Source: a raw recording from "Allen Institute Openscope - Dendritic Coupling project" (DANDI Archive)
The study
The authors image layer 2/3 or layer 5 pyramidal neurons in awake, head-fixed mice to ask whether coupling between distal apical dendrites and cell bodies depends on how well visual input matches predictions. Mice were habituated to Gabor sequences and natural movies, whose patterns were violated in later sessions.

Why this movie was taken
It is one of many recordings, not chosen for what it shows, from a session with only forward movies. Male mouse 656228 (Cux2-CreERT2;Camk2a-tTA;Ai93, 95 days old), free to run on a wheel; anteromedial visual area. Layer 2/3 pyramidal neurons express GCaMP6f (brighter when calcium rises). Two planes imaged together by two-photon: left, nominal 54 µm, aimed at apical dendrites (may include upper somata); right, 152 µm, aimed at cell bodies. Bright cells may ghost between panels. Contrast is fixed, set separately per panel. Authors motion-corrected and denoised; three raw frames (9.5 Hz) averaged per frame, about 0.31 s apart, 0 to 50.12 s. Scale not recorded. Movies: 'worms' 0.7-9.8 s, 'Touch of Evil' 10.8-19.8 and 20.8-29.8 s, 'worms' 30.8-39.8 s, 'flower' 40.8-49.8 s; blank screen between. Running was mainly at about 0-5, 15-22.5 and 35-42.5 s.

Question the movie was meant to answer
How does calcium signal in the dendritic and somatic planes behave over time during familiar movies and running?

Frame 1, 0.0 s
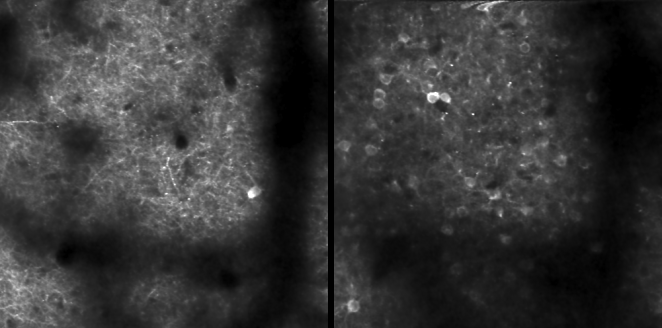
Layer 2/3 pyramidal neurons in a higher visual area are being watched at two depths. Their apical dendrites rise toward the surface and branch into a fine mesh, filling the shallower plane, where inputs from other cortical areas and thalamus are known to arrive. Their cell bodies, in the deeper plane, integrate dendritic and local input and fire. Spikes open voltage-gated calcium channels and GCaMP6f brightens within tens to hundreds of milliseconds, then fades over several hundred more; dendritic calcium can also come from NMDA receptors, local dendritic spikes or back-propagating action potentials. The recording can test whether the two compartments change together as familiar movies and running come and go.

At this moment the mouse is running before a blank screen. Most visible somata are dim rings, because the indicator is largely kept out of the nucleus, which suggests low calcium. Two touching cells beside a dark vessel profile are much brighter, as is one compact body in the dendritic plane, probably an upper soma; one frame cannot separate firing from strong expression. Large surface vessels probably cast the broad dark bands across both planes, hiding neurons rather than marking silent ones. The dendritic mesh is diffusely lit, with a few brighter processes, which sets the baseline for later changes.

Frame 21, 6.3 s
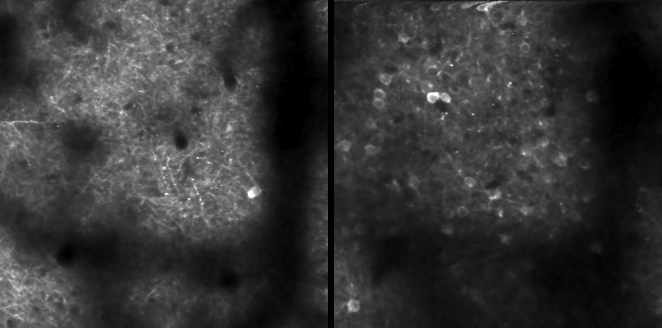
Calcium activity is sparse and local as the first 'worms' movie plays. In the dendritic plane, a thin process near the bright upper soma is faint at first, begins to show as dots around 4.1 s, lights along a beaded length by 5.4 s and is partly faded at 6.3 s. That time course fits a GCaMP6f transient. The beads could be spines or swellings on a dendrite, or boutons if this is an axon. Local synaptic input or a back-propagating spike could drive it, and its parent soma cannot be identified here.

In the somatic plane, a compact spot brightens at 4.1 s and has largely faded by 5.4 s, probably a process crossing the plane. Most ring-shaped somata show no clear change. The two bright touching cells also hold steady, favouring strong expression or lastingly high calcium over a brief burst. Running stops near 5 s without a visible population-wide shift, so one transient close to that time cannot be assigned to running or to the movie.

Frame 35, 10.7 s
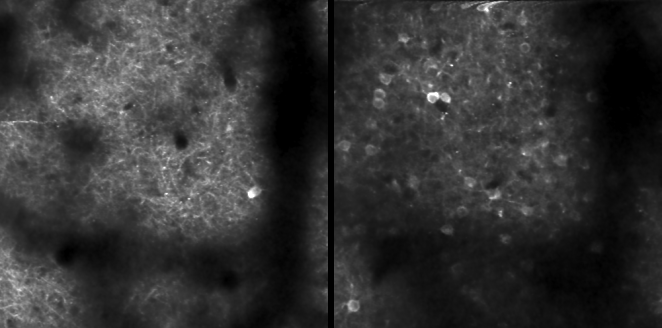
Individual dendrites, not the whole population, carry the clear calcium events as the 'worms' movie ends. The beaded process has dimmed by 6.9 s, completing its transient. At 7.6 s a bent segment, a curved one beside it and a fainter one below flare together along their lengths, and all are near baseline by 8.2 s. Continuous brightening within one 0.3 s frame suggests calcium entry along whole branches, probably of one apical tuft, driven by a back-propagating spike or a local dendritic spike rather than input to a single spine.

In the somatic plane, an elongated body to the right of the two bright cells, perhaps a rising dendrite or a small soma, begins to brighten at 7.3 s and peaks with the branches at 7.6 s, so it could be part of the same neuron. It brightens again at 8.8-9.1 s, but mainly at its upper tip and together with two small spots elsewhere, while the branches stay dark. That could be a weaker event that fails to reach the tuft, or a second process overlapping the first. Most ring-shaped somata stay dim, and neither plane shifts broadly when the screen goes blank near 9.8 s. The mouse is mainly still, so these transients do not require running.

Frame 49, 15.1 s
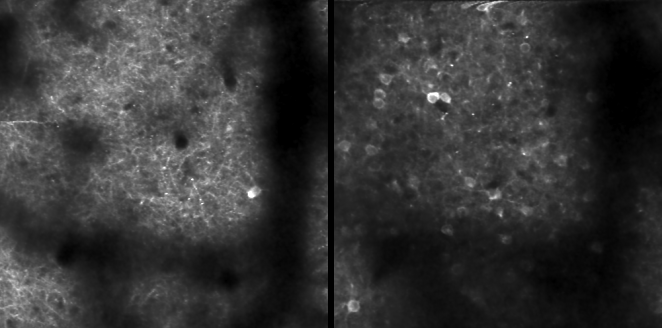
A layer 2/3 pyramidal neuron now gives the first clear somatic calcium transient, probably from a burst of spikes. Its cell body, at the edge of the lower vessel shadow, is a dim ring at 10.7 s and bright by 11.3 s. It stays bright at 12.3 s, falls by 12.9 s and is near baseline at 13.6 s. Staying high for about a second suggests several spikes, since GCaMP6f fades faster after one. Another soma, to its right, brightens weakly over the same period.

The rise falls close to the start of 'Touch of Evil' at 10.8 s, while the mouse is mainly still, so a visual response is plausible, but one event cannot rule out spontaneous firing. No matching branch flares in the dendritic plane; the neuron's tuft may lie elsewhere or under the shadow.

At 15.1 s, as running resumes, scattered dots brighten in both planes, probably spines, boutons or crossing processes. Most somata do not change, so running has no visible population-wide effect yet.

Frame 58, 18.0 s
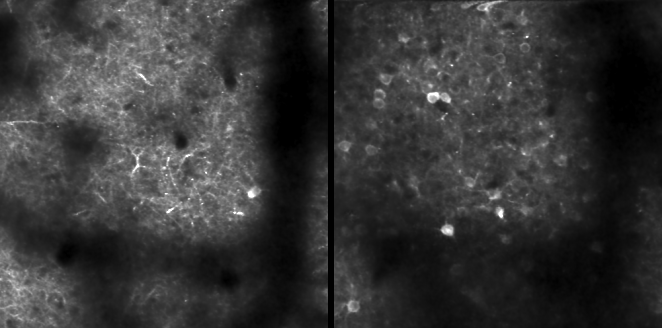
Layer 2/3 neurons now show a burst of calcium entry in both compartments at nearly the same time, the clearest sign so far of soma and dendrites rising together. Two somata, dim at 17.0 s, begin to brighten by 17.7 s and are bright at 18.0 s, probably from several spikes each. The larger, at the edge of the lower vessel shadow, is probably the neuron that fired near 11.3 s. A compact process elsewhere in the somatic plane, well away from both, rises with them.

In the dendritic plane, a forked branch and several separate segments follow the same course. One segment lies almost directly above the smaller soma, so it could belong to that cell's apical dendrite, carrying back-propagating spikes. A ghost is unlikely, since the segment is slender and strong, whereas even the brighter soma leaves only a faint, blurred copy of itself in the dendritic plane. Frames averaged over about 0.3 s cannot show which compartment led.

A beaded process brightens earlier, from about 16.4 s, so not all dendritic signal follows these somata. Most other somata stay dim, although the mouse has been running for about 3 s.

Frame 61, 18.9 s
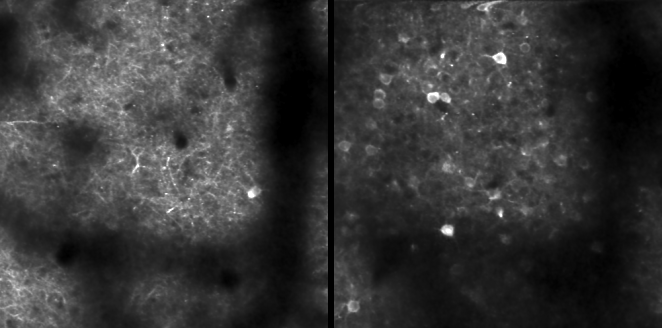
Activity passes to another layer 2/3 neuron while the earlier group winds down. Toward the top of the somatic plane, a soma that is a dim ring at 18.3 s brightens slightly by 18.6 s and strongly by 18.9 s, along with a process leaving its side, probably a dendrite invaded by the same spikes. Its nucleus stays darker, as expected for cytosolic GCaMP6f. A compact spot nearby brightens with it, as do small dots almost directly above it in the dendritic plane; a faint ring there is probably the soma's ghost, but the sharpest dot could be one of its branches. A blurred soma lower down also rises, perhaps slightly out of focus.

The earlier burst decays as two groups. The curved and short segments have largely faded by 18.6 s, together with the compact process in the somatic plane, whereas the fork and the segment above the smaller soma decline together more slowly. By 18.6 s the smaller soma has lost about half of its rise while that segment keeps most of its own, which weakens their pairing. The fork and segment better match the larger soma, which stays bright through 18.6 s, suggesting continued spiking, so they could be its tuft. The mouse is running throughout, yet neurons still rise at different times rather than together.

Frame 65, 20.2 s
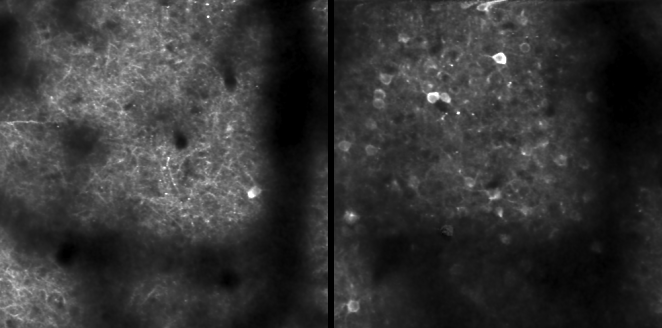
Calcium clears from the earlier burst at different rates in dendrites and somata, while one upper neuron stays active. In the dendritic plane, the fork and the short segment below it are much dimmer by 19.2 s and near baseline by 19.5 s. The larger soma at the shadow edge fades more gradually, until 20.2 s. Thin dendrites generally clear calcium faster than somata, so a shared cell remains possible but unproven; the soma's patchy look at 20.2 s may be a denoising effect.

The upper soma stays bright throughout, suggesting repeated spiking. The compact spot that rose with it fades by 19.5 s, weakening the idea that it belongs to this neuron. The blurred soma lower down also fades, completing a small transient.

A dot near the two touching cells flares by 19.9 s, and a blurred soma near the lower left vessel shadow brightens by 20.2 s. The screen went blank at about 19.8 s, but these local events do not show an offset response. The beaded process remains bright independently of the fork.

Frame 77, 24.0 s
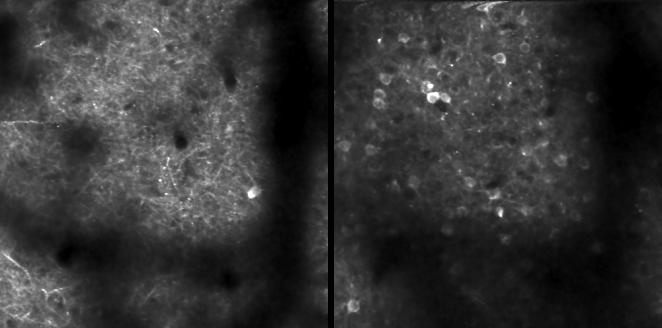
Individual layer 2/3 neurons keep firing in separate bouts as 'Touch of Evil' repeats from 20.8 s, then several rise within about a second and a half of each other. The upper soma dims by 21.4-22.1 s, brightens again by 22.7 s and is falling by 24.0 s, so a second burst follows its first. The smaller soma active at 18.0 s brightens by 22.7 s and fades by 24.0 s, but the segment above it stays dark this time, which weakens that pairing further. The left of the two touching cells, steady until now, jumps within one frame at 23.0 s and has mostly faded by 24.0 s, probably after a brief burst, so its high baseline hides an active cell.

Beyond the vessel shadow, several dendritic processes light along their lengths by 23.3 s, probably whole-branch calcium entry in one or more tufts. A segment near the upper edge and the lower of two stacked somata rise by 23.6 s, and a compact spot above the touching cells flares at 24.0 s.

The larger shadow-edge soma shows at most a weak rise at 21.4-22.1 s, unlike its strong transient after the first onset, which weakens the case for a reliable onset response. Running ends near 22.5 s, yet activity does not stop with it; this staggered cluster could reflect the movie, the stop or chance.

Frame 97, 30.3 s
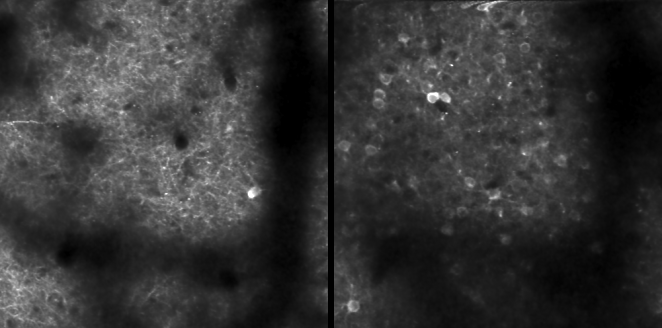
Layer 2/3 activity settles into a quieter stretch, broken by a few local bouts, while 'Touch of Evil' is still playing and the mouse is nearly still. By 24.9 s the upper soma is again a dim ring, the compact spot above the touching cells has largely faded, and the processes beyond the vessel shadow are losing their flare, as expected when spiking or local dendritic calcium entry stops and calcium is cleared. The smaller soma near the lower shadow fades more slowly over several seconds, so some continued firing is likely.

A long, straight, beaded process lights at 24.9-25.5 s, and a segment beyond the shadow flares near 27.4 s. The elongated body in the somatic plane brightens at 27.4-27.7 s without a clear flare of the bent segments that joined it at 7.6 s. The short and curved dendritic segments that faded early after 18.0 s rise weakly twice, near 27.1-27.4 s and 28.1-28.4 s, as does the compact process in the somatic plane. Rising together repeatedly suggests that these pieces are one neuron crossing both planes.

The movie alone therefore does not sustain the earlier activity. Quieting after running fits a lower arousal state, but in this area running goes on average with lower activity during visual stimulation [PMC8967903], so movie content or chance could also explain it. The blank near 29.8 s brings no obvious offset response.

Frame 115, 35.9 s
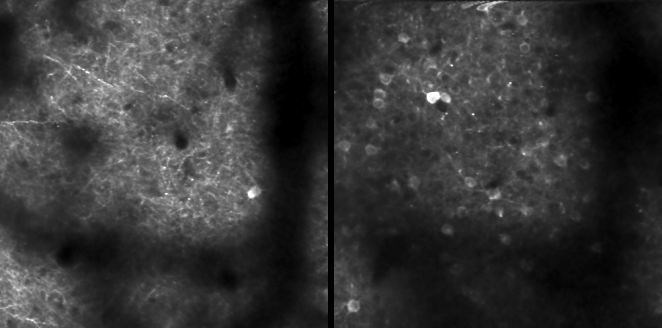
A layer 2/3 neuron enters a prolonged high-calcium state, probably through repeated spiking, as 'worms' plays again. The left of the two touching cells still has a dimmer centre at 30.3 s, brightens by 32.2 s and peaks in three waves, near 32.8, 34.5 and 35.9 s, with a clear dip at 35.3 s, while its neighbour changes little. Separate waves suggest separate bouts of firing rather than one plateau, and follow its brief burst at 23.0 s; strong expression may explain its high baseline, but expression cannot rise within seconds. The first wave follows the start of 'worms', but also a slow run averaging about 4 cm/s from 30 to 32.5 s, so neither can be singled out. The cell then stays active while the mouse is almost still; its steadiness during the first 'worms' argues against a fixed response. Two other somata, one blurred, brighten briefly at 31.2 s, and the lower of two stacked somata flares at 33.4 s.

In the dendritic plane, the long, straight, beaded process that lit near 25.2 s is faint at 34.4 s and bright along its length by 35.9 s, as a segment beyond the lower shadow also lights. These could be tuft branches or axons. The timing fits renewed running, but one coincidence does not establish a cause.

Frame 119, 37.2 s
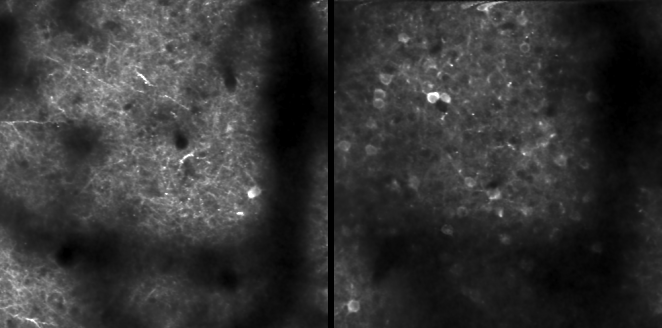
Calcium entry returns to a set of dendritic segments seen before, while the mouse runs and 'worms' plays, as the prolonged somatic event winds down. A short segment near the straight beaded process is faint at 36.3 s and bright by 36.6 s. A curved segment below a small vessel profile and a short one below the bright upper soma begin to rise at 36.6 s and are bright by 36.9 s; all three remain bright at 37.2 s. The same three flared together at 18.0 s and weakly near 27-28 s, so despite the slight stagger they are probably pieces of one tuft passing obliquely through the plane. Back-propagating spikes or local dendritic spikes could drive them. The straight process fades markedly between 36.9 and 37.2 s as its own transient winds down.

In the somatic plane, the left touching cell dims and regains a darker centre, suggesting its firing has slowed. A compact process, with a smaller one nearby, rises alongside the three segments, as it did at 18.0 s, and a blurred body next to it brightens more slowly. These are the best candidates for the deeper part of the same neuron, perhaps with its soma just out of focus, although no sharp ring-shaped soma joins them.

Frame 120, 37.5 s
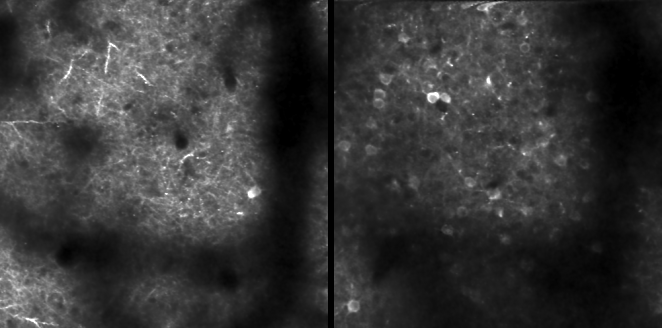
A second set of layer 2/3 dendrites takes up calcium while the first set stays loaded. In the dendritic plane, a sharply bent segment, a curved one beside it with a thinner extension, a fainter one below and a short one near the upper edge all go from near baseline to bright within one 0.3 s frame. These are the branches that flared together at 7.6 s. Their shared, abrupt onset along whole lengths, now repeated, suggests one apical tuft cut by the plane into pieces, driven by back-propagating spikes or a widespread dendritic spike; scattered synaptic input would be less likely to light them together.

In the somatic plane, the elongated body to the right of the touching cells brightens in the same frame, as it did at 7.6 s. A second coincidence strengthens the case that it is the trunk or small soma of the same neuron, although it is offset from the branches and also rose without them, near 27.7 s. The curved segment below the small vessel profile, from the earlier set, dims only slightly, while the straight process stays partly lit, so these bouts overlap during continued running.

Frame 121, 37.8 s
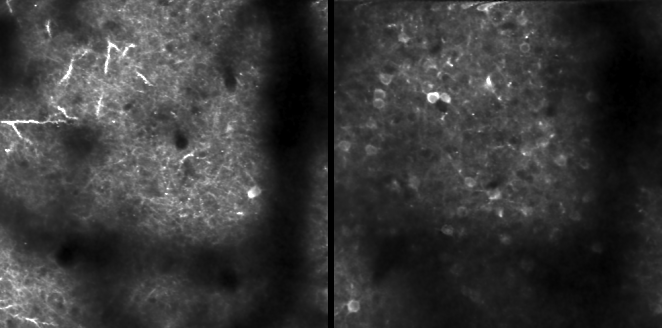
Calcium entry grows stronger and wider across the layer 2/3 dendrites that lit up just before. The bent, curved and lower segments, already active at 37.5 s, brighten further, so calcium entry probably continued, perhaps through a burst of spikes. New pieces join within one frame: a hooked segment beside the bent one, a crooked one lower down, and a straight process with a side branch that was only faintly visible before. The thick side branch and even filling suggest dendrite rather than axon for this process.

The shared rise could mean one large tuft cut into pieces by the plane. However, the late joiners stayed dark when the bent, curved and lower segments flared at 7.6 s, so they more likely belong to a second cell, or to branches recruited only by a stronger event.

In the somatic plane, the elongated body stays bright and a thin process extending from it becomes clearer, favouring a small soma or trunk with its own dendrite. The ring-shaped somata barely change, so this strong dendritic event, during running and 'worms', remains confined to a few neurons.

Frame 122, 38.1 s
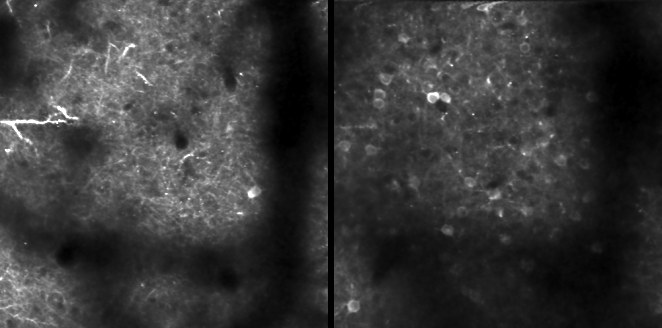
The active dendrites now split into two groups, which again favours at least two layer 2/3 neurons over a single large tuft. The bent, curved and lower segments, which rose first at 37.5 s, lose most of their signal within one 0.3 s frame, as does the short one near the upper edge; calcium entry has probably stopped and their thin branches are clearing it. The late joiners do the opposite: the straight process with its side branch and the crooked segment beside it grow brighter and fill further along their lengths, while the hooked segment stays bright. Continued spiking or a prolonged dendritic spike could keep calcium entering there. Branches of one cell with different local inputs remain possible, although the first group fired without the second at 7.6 s.

In the somatic plane, the elongated body fades with the first group, having risen with it both times, which supports a shared neuron. A faint line matching the straight process in position is probably its ghost. Most ring-shaped somata stay unchanged while the mouse keeps running.

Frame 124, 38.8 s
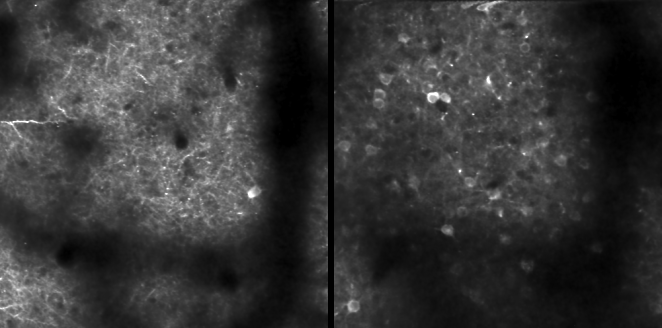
Calcium entry has stopped, or nearly so, in the second group of layer 2/3 dendrites, and their branches are now clearing it. The straight process, its side branch and the crooked segment beside it are already dimmer and thinner at 38.5 s and fade further by 38.8 s, as does the hooked segment. The main shaft stays brightest, as expected if it started highest or clears calcium more slowly because it is thicker. The faint matching line in the somatic plane disappears too, as a ghost should.

In the somatic plane, the elongated body brightens again by 38.8 s, but the bent and curved dendrites keep fading. The relation looks one-sided: those dendrites have flared clearly only with the body, whereas the body also rises alone. That is expected if some spikes fail to load the tuft; in layer 5 about 40% of somatic transients fade before reaching it [PMC6974354]. Alternatively, two processes overlap there, since two small spots elsewhere brighten with the body now, as near 9.1 s, but not in its bouts with the dendrites.

The shadow-edge soma shows a small rise at 38.5-38.8 s, and a small soma within the lower vessel shadow also brightens. The mouse is still running during 'worms', so neither sustains the dendritic event.

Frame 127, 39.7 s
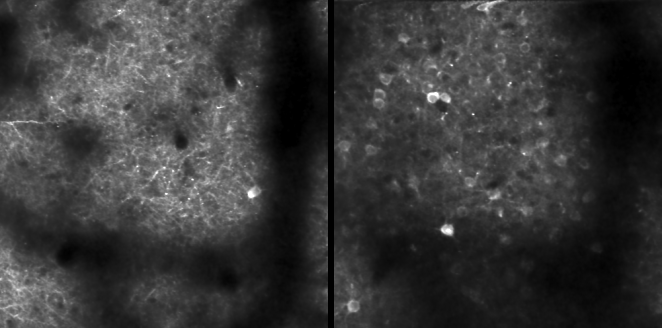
A layer 2/3 pyramidal neuron at the edge of the lower vessel shadow starts a strong calcium rise, probably from a burst of spikes, while the earlier events die away. After its small rise near 38.5 s its soma is dim again at 39.1 s, brightens by 39.4 s and is much brighter at 39.7 s. Its position suggests it is the larger soma active near 11.3 and 18.0 s. The rise begins before 'worms' ends, so it cannot be a response to the movie stopping; having fired both at rest and while running, this neuron does not need running either.

The diffuse signal across the somatic plane also climbs, reaching about 8% above its usual level by 39.4 s, the broadest change so far. It could be many weakly active fine processes during fast running, or scattered light from out-of-focus cells; ring-shaped somata do not brighten sharply with it, apart from a blurred one that rises by 39.7 s.

In the dendritic plane, a beaded segment below the central vessel profile brightens by 39.4 s, as the soma starts to rise. It could be a tuft branch, but lies well to one side. A short segment farther up appears by 39.1 s, before the soma. The elongated body and the small soma in the shadow fade by 39.4 s, and the straight process keeps clearing calcium.

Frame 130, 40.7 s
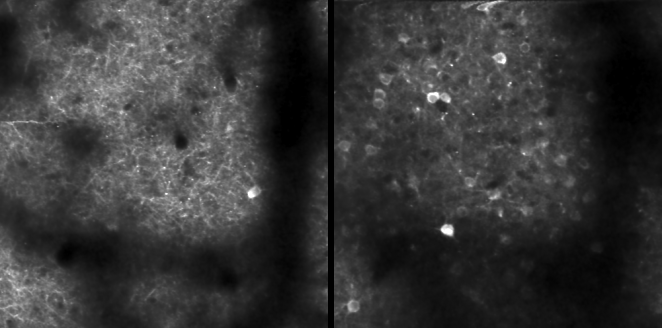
A second layer 2/3 neuron starts spiking strongly while the shadow-edge neuron keeps its calcium high. Near the top of the somatic plane, a soma in the position of the upper neuron active around 18.9 and 22.7 s goes from a dim ring at 39.7 s to bright at 40.0 s and stays bright to 40.7 s, suggesting a burst. Its rise falls within about 0.3 s of 'worms' ending near 39.8 s, so an offset response is possible, but the blanks near 9.8 and 29.8 s brought no clear rise, and running continues. The shadow-edge soma brightens further until about 40.3 s and holds, so it probably keeps firing.

The dendritic plane does the opposite: the beaded segment below the central vessel profile dims by 40.0 s and is near baseline by 40.3 s, as the short segment farther up also fades. This weakens the beaded segment's pairing with the shadow-edge soma, although thin branches can clear calcium sooner. A compact spot below the touching cells also flares by 40.3 s, too far from the upper soma to assign.

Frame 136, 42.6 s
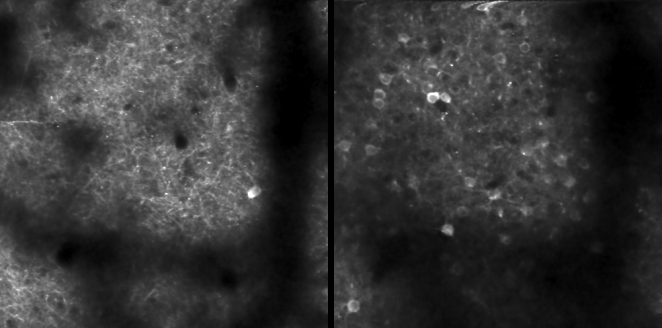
Two layer 2/3 neurons end their calcium bouts at different times as 'flower' starts at 40.8 s. The upper soma is already dimmer at 41.0 s and low by 41.3 s, suggesting a brief burst confined largely to the blank. The shadow-edge soma, with short processes leaving it, stays very bright until about 41.9 s, then drops sharply by 42.6 s. Roughly two seconds of high signal implies repeated spiking that has now probably stopped, although saturation could hide an earlier decline. A blurred soma near the right vessel shadow, which also rose with it near 12 s, peaks at 41.9 s.

In the dendritic plane, the fork and the segment above the smaller soma flare again, the pair that rose near 18.0 s. The segment is up by 41.3 s, both peak at 41.6 s, and both are near baseline by 42.2 s. The shadow-edge soma is active both times and steps up slightly at 41.3-41.6 s, while the smaller soma stays dim, so the pair probably belongs to the shadow-edge neuron's tuft. That soma was bright without them near 11.7 s and from 40.0 to 41.0 s, so only some of its bursts seem to load these branches. In slices, back-propagating spikes fail to evoke calcium in some layer 2/3 branches [PMC8979587]. Most somata show no response to 'flower' onset.

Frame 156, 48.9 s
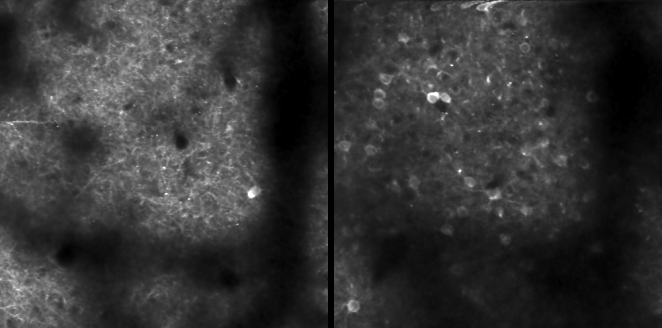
Layer 2/3 activity falls back to sparse, local events after running ends near 42.5 s, while 'flower' still plays. The shadow-edge soma dims further at 43.5 s and is a faint ring by 44.8 s, so its long burst has ended and calcium has been cleared. The blurred soma near the right vessel shadow also fades, to about a quarter of its peak by 43.5 s. No ring-shaped soma clearly rises afterwards, and the diffuse signal in both planes has settled back.

In the dendritic plane, a beaded process below the central vessel profile and a short piece near the lower shadow brighten by 44.8 s and stay visible at 45.7 s. The beaded process fades first, by 46.7 s. It is probably the one near the bright upper soma that lit at 5.4 s, and could be dendrite or axon; no soma rises with it.

By 48.9 s, the tip of the elongated body right of the touching cells and a compact spot beside a dim soma brighten together, as they did near 9.1 and 38.8 s. That soma does not follow, so the spot may be a crossing process, and repeated pairing suggests one neuron or a shared input. Quieting after running fits lower arousal, but after 22.5 s activity first rose before it quieted, and two bouts cannot exclude chance or movie content.

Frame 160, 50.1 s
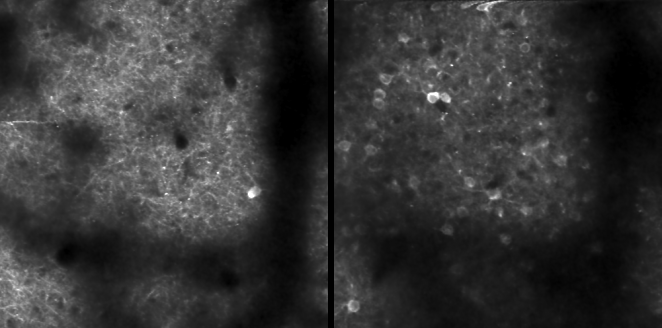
Calcium is cleared from the last active processes in the somatic plane, and the layer 2/3 neurons end the recording mostly quiet. The compact spot beside the dim soma is already weaker at 49.2 s and faint by 49.5 s, while the soma stays unchanged, which fits a crossing process. The tip of the elongated body stays bright until 49.2 s, then drops by 49.5 s to a slender, dim remnant joined to a thin process; another small spot nearby brightens with it at 49.2 s. This set was seen near 9.1 and 38.8 s, so the spots and tip may be pieces of one neuron. With no nucleus-excluding ring, the body looks more like an obliquely cut dendrite, or two overlapping ones, than a small soma.

In the dendritic plane, a single dot brightens by 49.5 s and persists, perhaps a spine, bouton or crossing branch. Because it precedes the end of 'flower' near 49.8 s, it is not an offset response, and no soma rises by 50.1 s.

Across the recording, brief bouts in a few cells or branches dominate. Some groups rise together across planes more than once, which makes shared neurons likely without tracing them, and neither running nor a movie drives most somata together.

